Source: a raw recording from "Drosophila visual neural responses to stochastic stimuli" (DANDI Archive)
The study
The authors altered ion channel expression in single cell types of the fruit fly motion-detection circuit, to ask how input timing sets speed tuning. T4 (light edges) and T5 (dark edges) are direction-selective; T4 is excited by Mi1 and Tm3 and inhibited by Mi4 and the amacrine cell CT1.

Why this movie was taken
It is one of many recordings, from flies with altered cell types and genetic controls, collected to compare T4/T5 responses. This living female carries RNAi against the calcium channel cacophony in CT1; the imaged cells are T4 and T5 in the optic lobe, with GCaMP6f (brighter when calcium rises), by two-photon at 930 nm. Left: fluorescence. Right: dF/F against each pixel's 25th percentile in this clip, grey, -56.2% (black) to +510.4% (white). Clip 0 to 59.69 s, 195 frames, each averaging 4 raw frames (raw 1-780 of 12762) at a stated 13 Hz (series header says 3 Hz, taken as an error). Scale not recorded. The session included isolated bars, but what was shown here is not stored. Stripes or uniform flicker are probably stray stimulus light; motion correction can leave black margins and jumps (16 raw frames were moved back). Not chosen for content; may be uneventful.

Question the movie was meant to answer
Where and when, if at all, does T4/T5 calcium change during this minute of a visual-stimulus session in a fly with cacophony knocked down in CT1?

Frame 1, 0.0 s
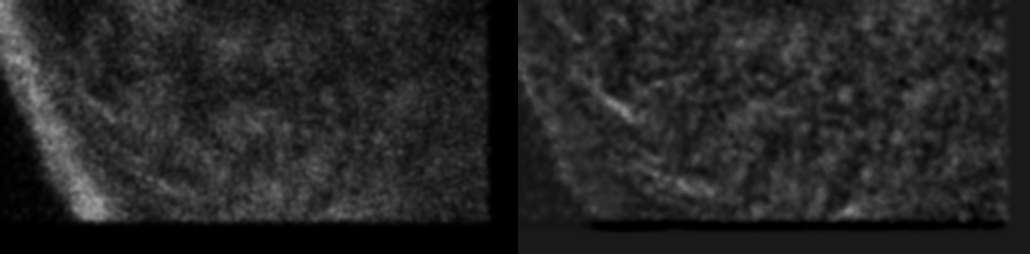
T4 and T5 neurons compute the direction of local motion, T4 for light edges and T5 for dark ones. From other work, T4 dendrites lie in medulla layer 10 and T5 dendrites in the first lobula layer, and both send axons to four lobula plate layers, each tuned to one cardinal direction (PMC7655108). A T4 cell compares Mi1 and Tm3 excitation with inhibition from Mi4 and CT1 at neighbouring points in space. CT1 also reaches T5 dendrites. Cacophony is the voltage-gated calcium channel that drives transmitter release, so its knockdown should weaken CT1's GABA output, and the experiment asks how that changes T4/T5 responses.

At this moment a few thin neurites just inside the tissue edge probably hold raised calcium. They reach a dF/F near 190%, almost three times what the slight displacement of this frame could produce from the baseline image. Elsewhere GCaMP6f is dim and grainy, and dF/F is mostly low and mottled, as photon noise would be. The brightest structure, a band along the tissue edge, stays near baseline in dF/F, so it is probably a layer densely packed with labelled processes at rest. Which neuropil layer this is cannot be told here.

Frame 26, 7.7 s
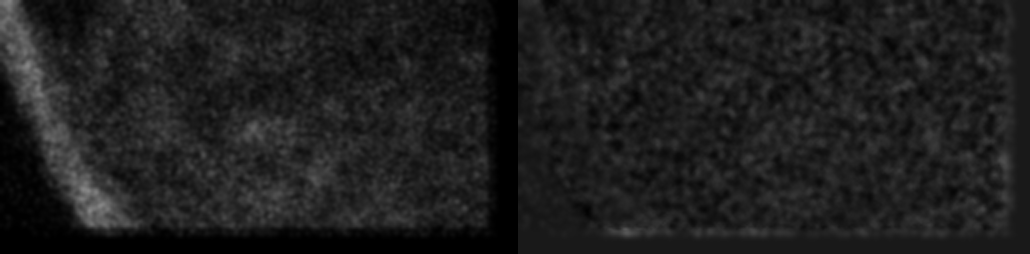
The T4 and T5 neurites settle to resting calcium over the first two seconds and then stay there, with no response that rises and spreads. The thin streaks inside the tissue edge are still bright at 0.3 s, gone by about 0.9 s and do not return, while the median fluorescence of the neuropil falls by roughly a fifth from its opening level and levels off.

That loss is about as fast as GCaMP6f decay, and it occurs both in the streaks and diffusely across the neuropil, so it is probably the tail of a response that began before the clip. The edge band keeps its place, which gives no sign of a large focus shift. A faint patch in the middle of the neuropil shows little dF/F, so it probably reflects denser label or higher resting fluorescence. The late rise along the lower border follows the frame's realignment, not neurons.

The faint light outside the tissue is also steady here, so the screen brightness probably is too. The quiet therefore cannot be assigned to CT1 knockdown; the cells were probably not being driven.

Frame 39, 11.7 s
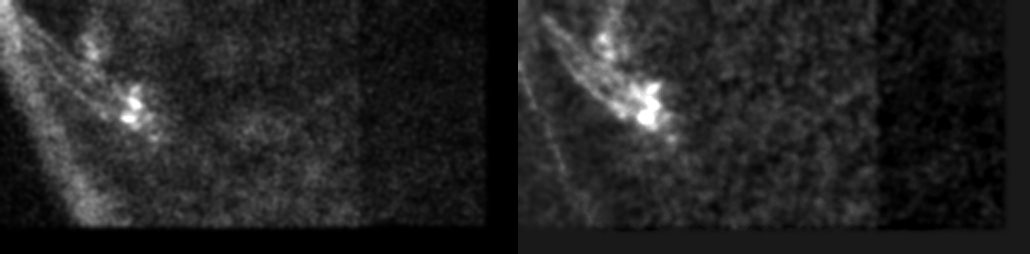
T4 and T5 neurites now begin to respond, probably to a brightening screen: the light outside the tissue starts to climb at about 9 s, and diffuse GCaMP6f signal rises with it. At 10.2 s calcium jumps in a compact cluster at the faint central patch, so that patch contains neurites able to respond; it is strongest by 10.5 s, halved by about 11.4 s and near baseline at 11.7 s. From 11.4 s thin, roughly parallel fibres inside the tissue edge light up, and by 11.7 s they lead into bright puncta at the top of the dF/F scale, far above what displacement could produce. The straight brightness step across the neuropil is not neural.

The upper end of the edge band, from which these fibres run, has also begun to brighten without moving. The fibres are therefore probably T4 or T5 processes linking the band to the puncta, and both may belong to the same stimulated columns. Because these neuropils are retinotopic, the two sites probably view different points in space. Excitation clearly reaches these cells, but CT1's contribution cannot be judged without controls.

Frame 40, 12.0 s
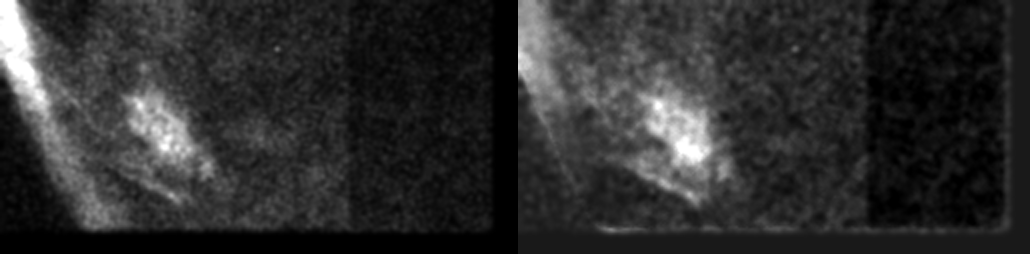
Calcium is now travelling through two T4/T5 structures at once. In the neuropil it has moved within about 0.3 s from the compact puncta to a broader, elongated cluster just beside them and farther along the neuropil, while another thin process below the cluster brightens. In the edge band the upper half has risen to at least twice to three times its resting fluorescence, while the lower half is still near rest.

The band has hardly shifted sideways, so its rise is better explained by calcium in a dense layer of T4/T5 processes than by displacement; only its outer rim in dF/F is exaggerated by the steep tissue border. Band and neuropil start together at the same end, as expected if each is a retinotopic map reading the same moving edge. The screen is probably still brightening, so a light edge entering view is the likeliest drive.

The dark step across the far neuropil comes from realigned frames and need not mean that the brain moved. The central patch stays faint, so this is not a neuropil-wide response.

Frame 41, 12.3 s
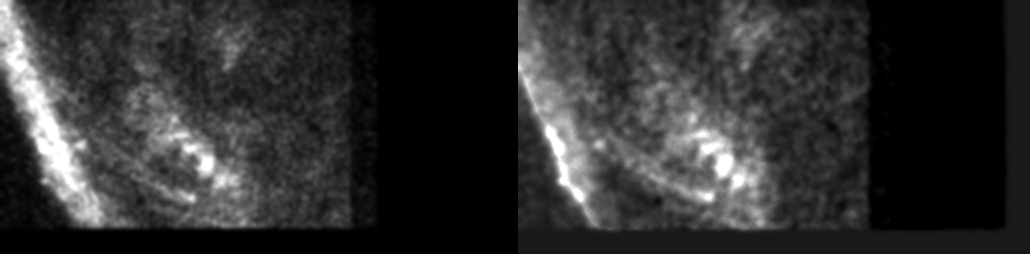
The calcium front has advanced along both T4/T5 structures. In the edge band the strongest signal now lies in the middle and lower half, about three times rest, while the upper end has started to fall. In the neuropil the broad cluster of 12.0 s has given way to compact puncta at its deeper, lower end, and the thin process beneath stays raised. Surviving puncta are probably swellings or terminals of the newly driven columns, with older ones already clearing.

A second, weaker patch brightens farther into the upper neuropil, so a parallel group of neurites is being driven at the same phase.

The wide empty margin shows that motion correction had moved some raw frames a long way, and these were put back. The edge band lies where it did before, so the sequence does not depend on that margin; a travelling calcium signal may even have misled the alignment. Some of the fine shape could still come from a small change of depth. CT1's role remains untested.

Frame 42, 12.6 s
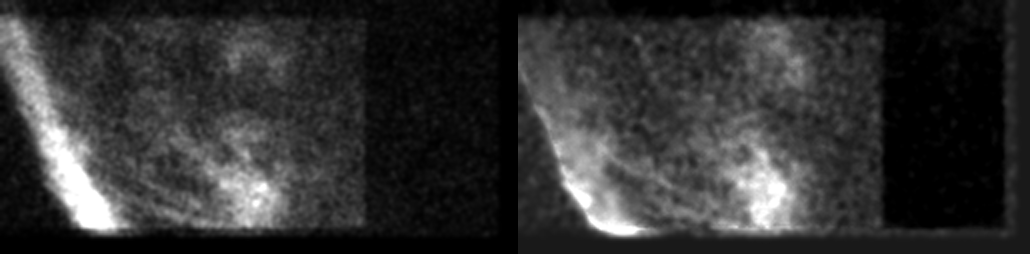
The T4/T5 calcium front continues to the lower end of the field. The edge band is now brightest over its lower half, two to three times rest, and its upper half is fading. In the neuropil the signal is strongest in a broader patch deeper in the tissue and closer to the lower border than the puncta of 12.3 s. Thin processes still run toward this patch from the tissue edge but are fainter.

The second patch, in the upper neuropil, has stepped farther from the edge as well, so two rows of neurites advance side by side. The compact central cluster that flashed at 10.2 s also rises again, moderately.

A signal that moves down a band whose own position is nearly fixed, in step with neighbouring neuropil, is best explained by retinotopic columns being driven in turn. Averaging displaced raw frames may blur puncta into the diffuse patch, so its exact outline is unreliable. Which direction in visual space this corresponds to, and what CT1 contributes, cannot be told.

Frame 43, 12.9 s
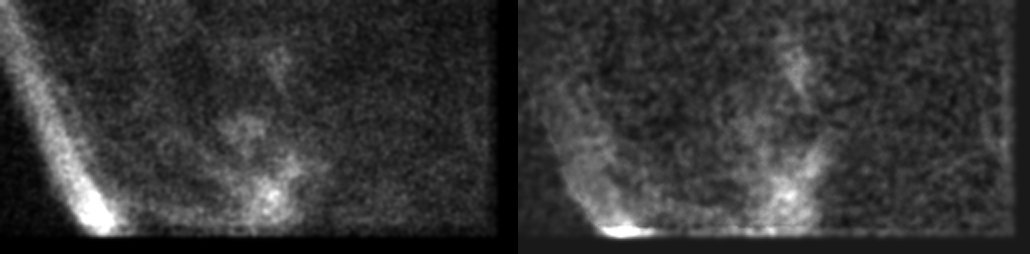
The T4/T5 calcium front has reached the lower end of the edge band and is leaving the field there. The band's lower end is still about two and a half times its resting fluorescence, while its upper end is close to rest. In the neuropil the patch near the lower border has shrunk and lost some of its peak, the thin processes running to it have mostly faded, and a dimmer cluster lies slightly farther from the edge, with a short branch angling away.

The upper patch has narrowed to a streak that has moved farther in as well. Between the two, the compact central cluster of 10.2 s is active again, with dF/F a little over half its earlier peak, so these neurites respond repeatedly.

The wide empty margin and brightness step are gone, so the signal does not depend on that displacement. Band, lower cluster and upper streak have all advanced in the same order, which favours calcium passing through retinotopic neighbours. Decline at the trailing end fits calcium clearance once the stimulus has passed.

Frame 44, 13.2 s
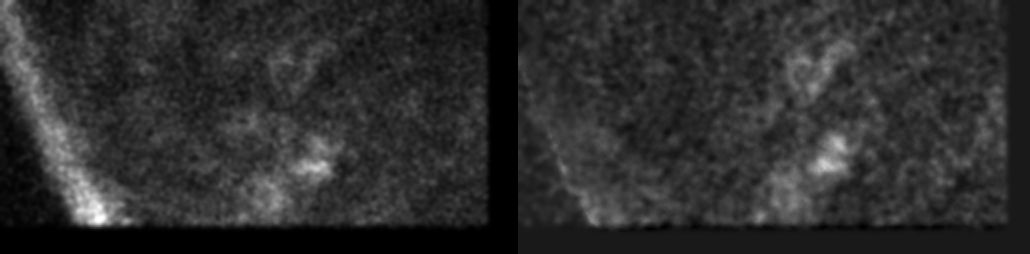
Calcium in the T4/T5 neurites has moved farther from the tissue edge. The patch near the lower border falls to a diffuse remnant while a compact, two-lobed cluster brightens just beyond it, near where the short branch lay at 12.9 s. The upper streak has advanced too, opening into a faint loop with a side branch, probably labelled processes around an unlabelled core.

The edge band is clearing: its lower end, the last part to be driven, has dropped to about twice rest, and the upper part is near baseline. The front took roughly 0.8 s to run the visible length of the band, and the neuropil signal has advanced by similar steps every 0.3 s since 11.7 s. Such regular progress in two structures at once is what a moving edge would produce in retinotopic maps, and a depth change cannot readily mimic it.

The central cluster of 10.2 s dims between the two active sites. CT1's contribution remains unknown.

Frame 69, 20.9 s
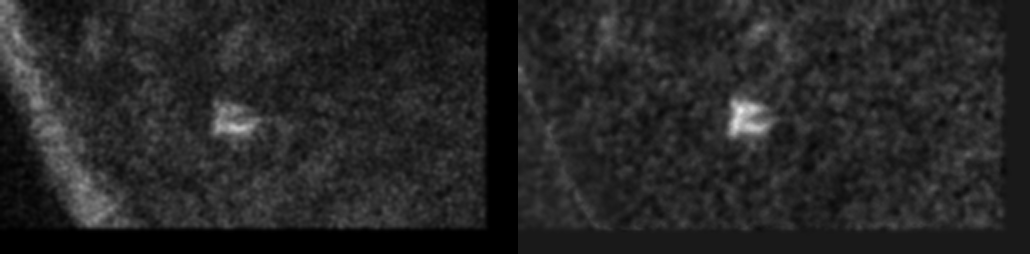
The T4/T5 wave first finishes crossing the field, and then the neurites respond again at other sites. At 13.5 s calcium is high at two sites deeper still, one in the upper far neuropil; they fade by 14.5 s as faint curved fibres brighten near the far margin, continuing the same advance until about 15.7 s. Local responses are then absent, but a diffuse raised level remains, much of it probably light from a screen that has stayed bright since about 13 s.

Around 18.5 s calcium rises just inside the edge band, forming small puncta by 19.1 s. At 19.4 s a separate compact cluster appears mid-neuropil, and by 20.9 s it has sharpened into a bright forked shape, probably the branches of one or a few cells. The edge band hardly responds.

This cluster is the one that flashed at 10.2 s and rose again at 12.9 s, so the same neurites are being re-excited. It has stayed high for over a second, longer than one brief drive would give, so its input is probably sustained or repeated. What drives it under steady brightness is unknown, as is CT1's contribution.

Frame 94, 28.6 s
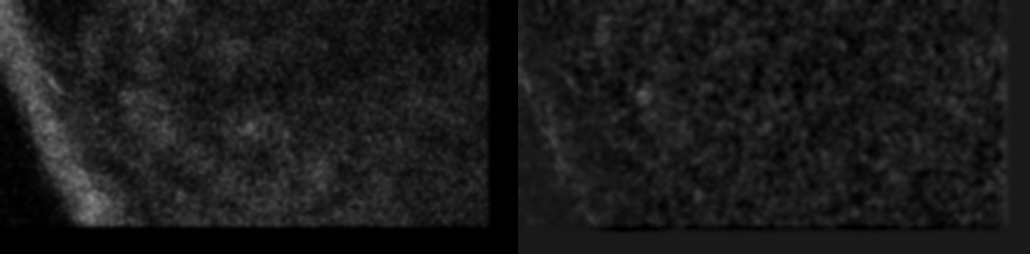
T4/T5 activity again shifts away from the tissue edge, then a second wave runs the same way. The forked cluster fades by about 21.8 s while weaker puncta brighten well beyond it, leaving a trace at 23.4 s. At 23.7 s calcium appears close to the upper edge band, and by 24.0 s that site is near the top of the dF/F scale. The signal then steps frame by frame through an elongated group of neurites and two bright lobes at 24.6 s to the lower mid-neuropil at 24.9 s and the far side by 25.5 s, at much the same pace and along much the same path as the wave of 11.7 to 13.5 s. It is gone by about 26.2 s, and the neuropil stays near rest afterwards.

Two things differ. The light outside the tissue now falls, from about 21.5 to 26 s, so the moving edge is probably dark. And the edge band, which had risen about threefold, rises by no more than half. A layer driven only by light edges would behave like this, which suggests T4 dendrites in the band and T5 input to the second wave; that identity is a guess. CT1's role remains untested.

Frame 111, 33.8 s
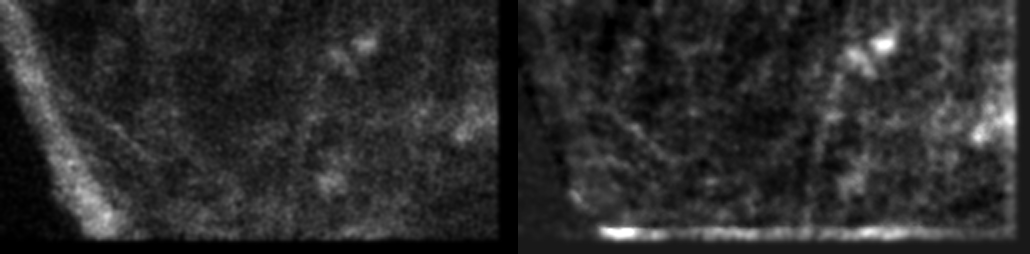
After about six seconds near rest, T4/T5 neurites respond again, and this time the first rise is far from the tissue edge. The light outside the tissue begins to climb at about 33 s, so the screen is probably brightening again. Calcium is faintly and diffusely raised on the far side at 32.9 s, and by 33.5 s a first punctum stands out there. By 33.8 s, paired puncta at the end of a thin process are near the top of the dF/F scale, with a broad patch at the far margin and a weaker cluster between them and the lower border. Thin fibres just inside the edge band also brighten, much like the opening streaks.

The far-side start is the reverse of both earlier waves, so a stimulus entering from the opposite side of the retinotopic map is likely, perhaps covering several positions at once.

The edge band has so far risen only slightly, mainly in its lower part, arguing against a general brightening. The frame has shifted, so a focus change could be revealing some of the fine processes. The bright lower border is realignment. CT1's role remains untested.

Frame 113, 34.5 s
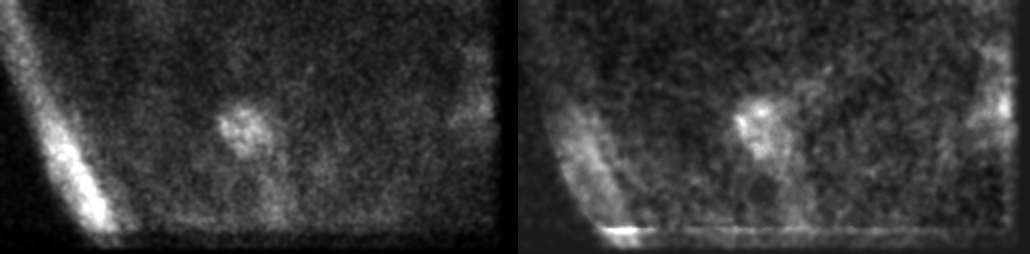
A wave of calcium is now moving through the T4/T5 neurites toward the tissue edge. The paired puncta fade by 34.2 s as an elongated strip lights up between them and a patch nearer the edge band. By 34.5 s most of the strip has gone, and a compact, lobed cluster remains at mid-neuropil with a fainter process leading toward the lower border.

The edge band joins in from its lower end: that end has roughly doubled by 34.2 s, and by 34.5 s the whole lower half is two to three times rest while the upper half is near baseline. The band has not shifted sideways, so this is probably calcium in its T4/T5 processes, travelling in the opposite direction to the wave at 12 s. Neuropil and band reversing together is strong support for a stimulus crossing the retinotopic map the other way, again while the screen is probably brightening.

The far patch stays bright and nearly in place, so not every active site belongs to the moving front. A small change of depth may affect which fine fibres are visible. CT1's role remains untested.

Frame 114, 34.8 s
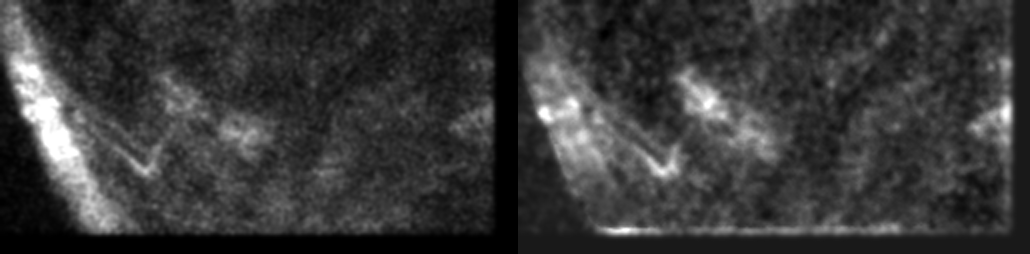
The T4/T5 calcium wave continues toward the tissue edge. The compact cluster of 34.5 s has given way to two connected-looking patches, a brighter, elongated one nearer the edge band and a dimmer one close to the old site, while the process toward the lower border has faded. This is what recruitment of retinotopic neighbours would look like, with the trailing cells clearing behind.

In the edge band the peak has moved up to the middle of its length, at more than three times rest, and the lower end is already falling. The band's position is nearly unchanged, so the brightness moves along the tissue rather than with it.

Thin paired fibres inside the band are bright and meet at a sharp hook beside the brighter patch. The hook's dF/F is well above what displacement could give, so these are probably neurites linking the active part of the band to the active neuropil, perhaps T4 axons bending toward their terminals. Focus may still sharpen them. The far patch also remains raised.

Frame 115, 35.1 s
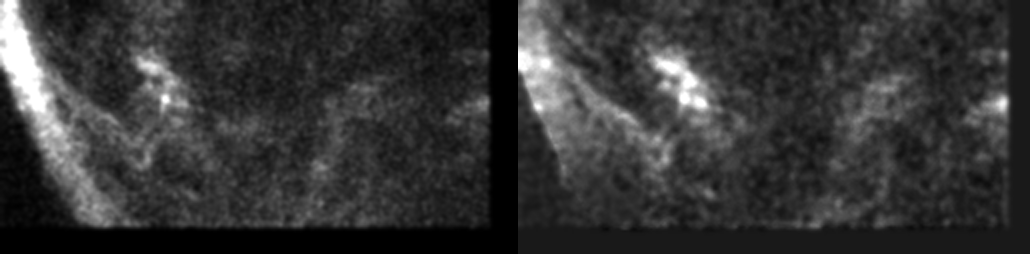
Calcium in the T4/T5 neurites is now concentrated nearer the tissue edge. Over about 0.3 s the patch closer to the edge band brightens into a chain of puncta near the top of the dF/F scale, probably varicosities or short branches, while its deeper neighbour almost fades. This is the third successive step toward the edge since 34.2 s, all of similar size, so retinotopic neighbours are probably being driven in turn.

The edge band tells the same story: its peak has moved into the upper half, at about three times rest, and its lower half is dimming, so the band's wave runs from lower end to upper end in step with the neuropil. The sharp hook blurs into a broader, branching process, either calcium clearing from it or a slight change of depth.

A curved strand also appears between mid-neuropil and the persistent far patch. It lies behind the front, so it is probably a separate group of neurites starting to respond. CT1's role remains unknown.

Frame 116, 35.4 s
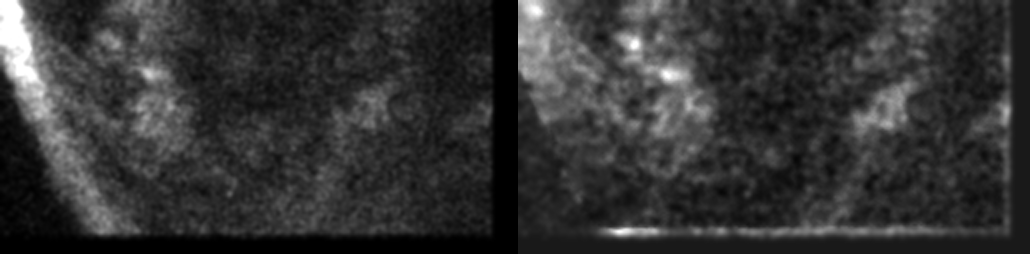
The T4/T5 wave has nearly reached the tissue edge, and a second group of neurites far behind it is strengthening. Within about 0.3 s the chain of puncta gives way to small bright spots closer to the edge band, above a broader, dimmer patch, and the centre of the active group has stepped toward the edge once more. In the edge band the peak is now at the upper end, about three times rest, and the lower half has returned almost to baseline, as expected if the stimulus has passed those columns.

The curved strand beyond mid-neuropil has gained a distinct lobed patch, with a tail toward the lower border, while the far-margin patch weakens. It rises after the front has gone by, so it is not part of the sweep; probably other neurites with slower or later drive are being excited as the screen brightens.

The hook and thin fibres lose their sharp outlines, from calcium clearing or a slight change of depth. CT1's role remains untested.

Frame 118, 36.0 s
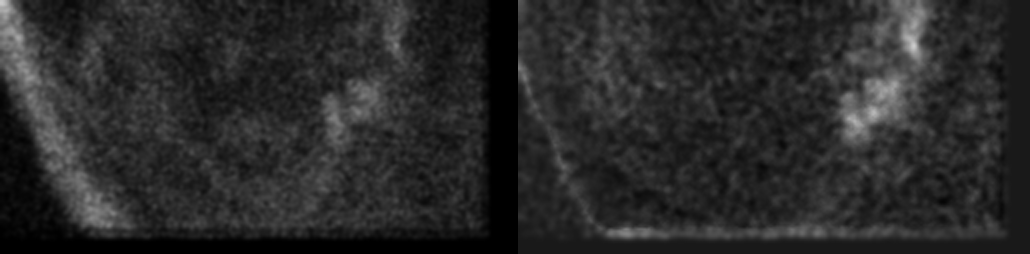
The T4/T5 wave ends at the tissue edge, while the group far from the edge stays active and extends. The last bright spots near the edge band, one step closer still, remain at 35.7 s, and by 36.0 s only faint texture is left there. The edge band clears from its upper end, the last part to be driven, falling from about two and a half times rest to one and a half within 0.3 s. That is a plausible GCaMP6f decay and needs no change of focus. The front took about 1 s to run the visible length of the band.

Meanwhile the far lobed patch gains a second lobe on its edge-facing side, and a separate segment farther along the same curved strand brightens steadily. The far-margin patch fades. Activity now follows a curved row of neurites, perhaps retinotopic neighbours or branches of a few cells driven together.

The opposite changes at the two sites rule out an overall brightness change. CT1's contribution remains untested.

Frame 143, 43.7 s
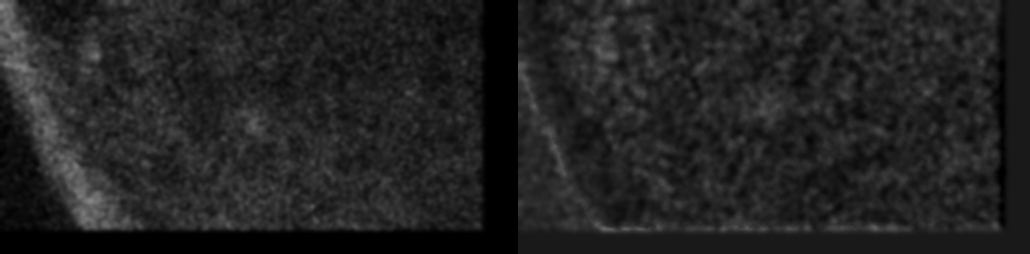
The T4/T5 neurites far from the tissue edge stay active for another two to three seconds, then return to rest. By 37.2 s the lobed group still has high calcium, with small side branches, and faint signal reaches toward the lower border. From about 37.8 s the upper part dims while this lower limb brightens, completing a curved strand; by 40.0 s only traces remain. The strand keeps at least half of its peak dF/F from 35.1 to 38.8 s, longer than the roughly one-second decay of GCaMP6f, so it probably received sustained or repeated drive. The changing balance along it suggests retinotopic neighbours or connected branches peaking at different times. The edge band is near baseline throughout, making a large focus shift less likely.

At 40 to 41 s the central cluster seen at 10.2 s and 20.9 s rises weakly, and at 42.5 s thin fibres converge faintly on a branch point inside the edge band, leaving a weak patch at 43.7 s. These could be small new responses or, for the fibres, refocusing. The light outside the tissue is steady and high by about 38 s, so the screen probably stays bright; CT1's role cannot be inferred.

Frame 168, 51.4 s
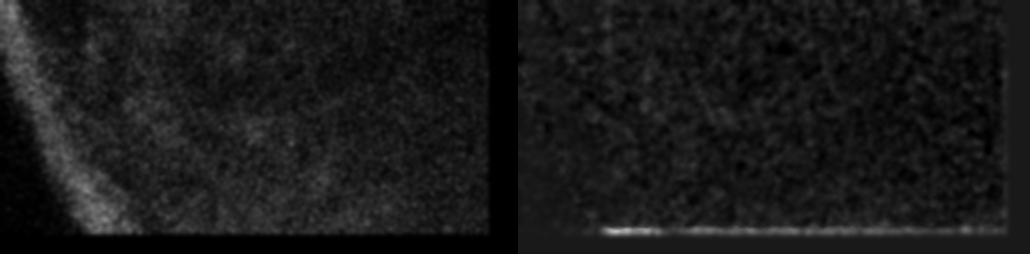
A fourth wave crosses the T4/T5 neurites, from the far side to the tissue edge, and then they rest. The weak patch of 43.7 s has gone by 44.9 s. At 46.2 s calcium rises in compact clusters toward the far side, and by 46.5 s the brightest is at the top of the dF/F scale, with weaker ones at mid-neuropil. Signal then passes through the upper mid-neuropil at 46.8 to 47.1 s to short, roughly parallel fibres leading into a bright spot near the edge band at 47.4 s, and to a last site at the upper edge at 48.0 s. A separate thin process toward the lower border brightens with it. Faint traces remain at 48.9 s, and all is near baseline by 50.2 s, consistent with GCaMP6f decay.

The order matches the wave of 33.8 to 35.7 s, but the light outside the tissue now falls, so the moving edge is probably dark, and the edge band stays near baseline except for a small rise at its top. As at 24 s, the neuropil responds to the darkening sweep and the band does not. That fits a band of T4 dendrites responding only to light edges, though this movie cannot prove the layer's identity. CT1's role remains untested.

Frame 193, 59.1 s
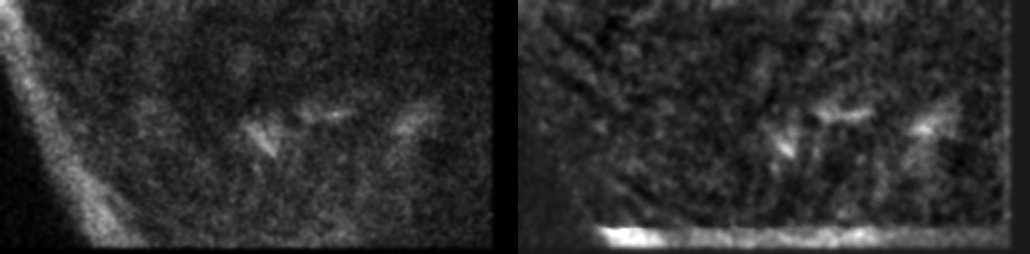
The T4/T5 neurites rest for about seven seconds, then respond again, first far from the tissue edge and then closer to it as well. A faint streak in the upper mid-neuropil at 52.6 s is barely above the noise. At about 57.5 s calcium begins to rise on the far side, just as the light outside the tissue starts to climb, so the screen is probably brightening. By 57.8 s a broad, curved, branching strand is active in the far half, much like the row active from 36 to 38 s. By 59.1 s that strand has broken up: a compact patch stays bright at the far side, while a short strip persists and a wedge-shaped cluster lights up toward mid-neuropil, probably neighbouring branches or cells.

This advance is slower than the earlier sweeps and the far sites persist, so several positions driven together fit as well as a stimulus crossing the map. The frame at 59.1 s is displaced, with stronger dF/F texture throughout, so refocusing may sharpen these shapes; the clusters also stand out in fluorescence. The edge band brightens only at its uppermost end, where the displacement brings new tissue into view, so no wave along it can be claimed. Without controls CT1's role remains untested.

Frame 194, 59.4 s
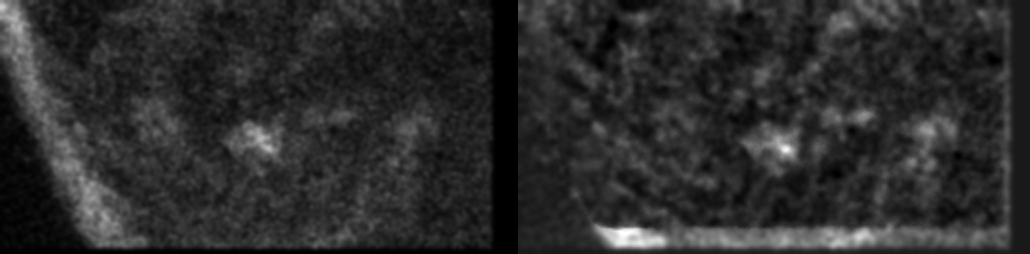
Calcium activity in the T4/T5 neurites shifts its weight toward the tissue edge. Within about 0.3 s the wedge-shaped mid-neuropil cluster fills out into a broader, lobed group reaching closer to the edge band. Meanwhile, the short strip beyond it weakens into separate spots, and the far patch dims, leaving a few faint puncta below it. Calcium is probably rising in adjoining branches or retinotopic neighbours while it clears from the farther ones, continuing the far-to-near order. Opposite changes at these sites rule out an overall brightness change.

Movement still contributes: the edge band slides slightly outward and the cluster moves the same way, while the strip and far patch hardly follow. A patch between the cluster and edge band also sharpens in fluorescence with little dF/F, probably resting label coming into focus, so some of the cluster's new shape may be refocusing.

The response is still under way, so its decay is unseen, and CT1's role remains untested.

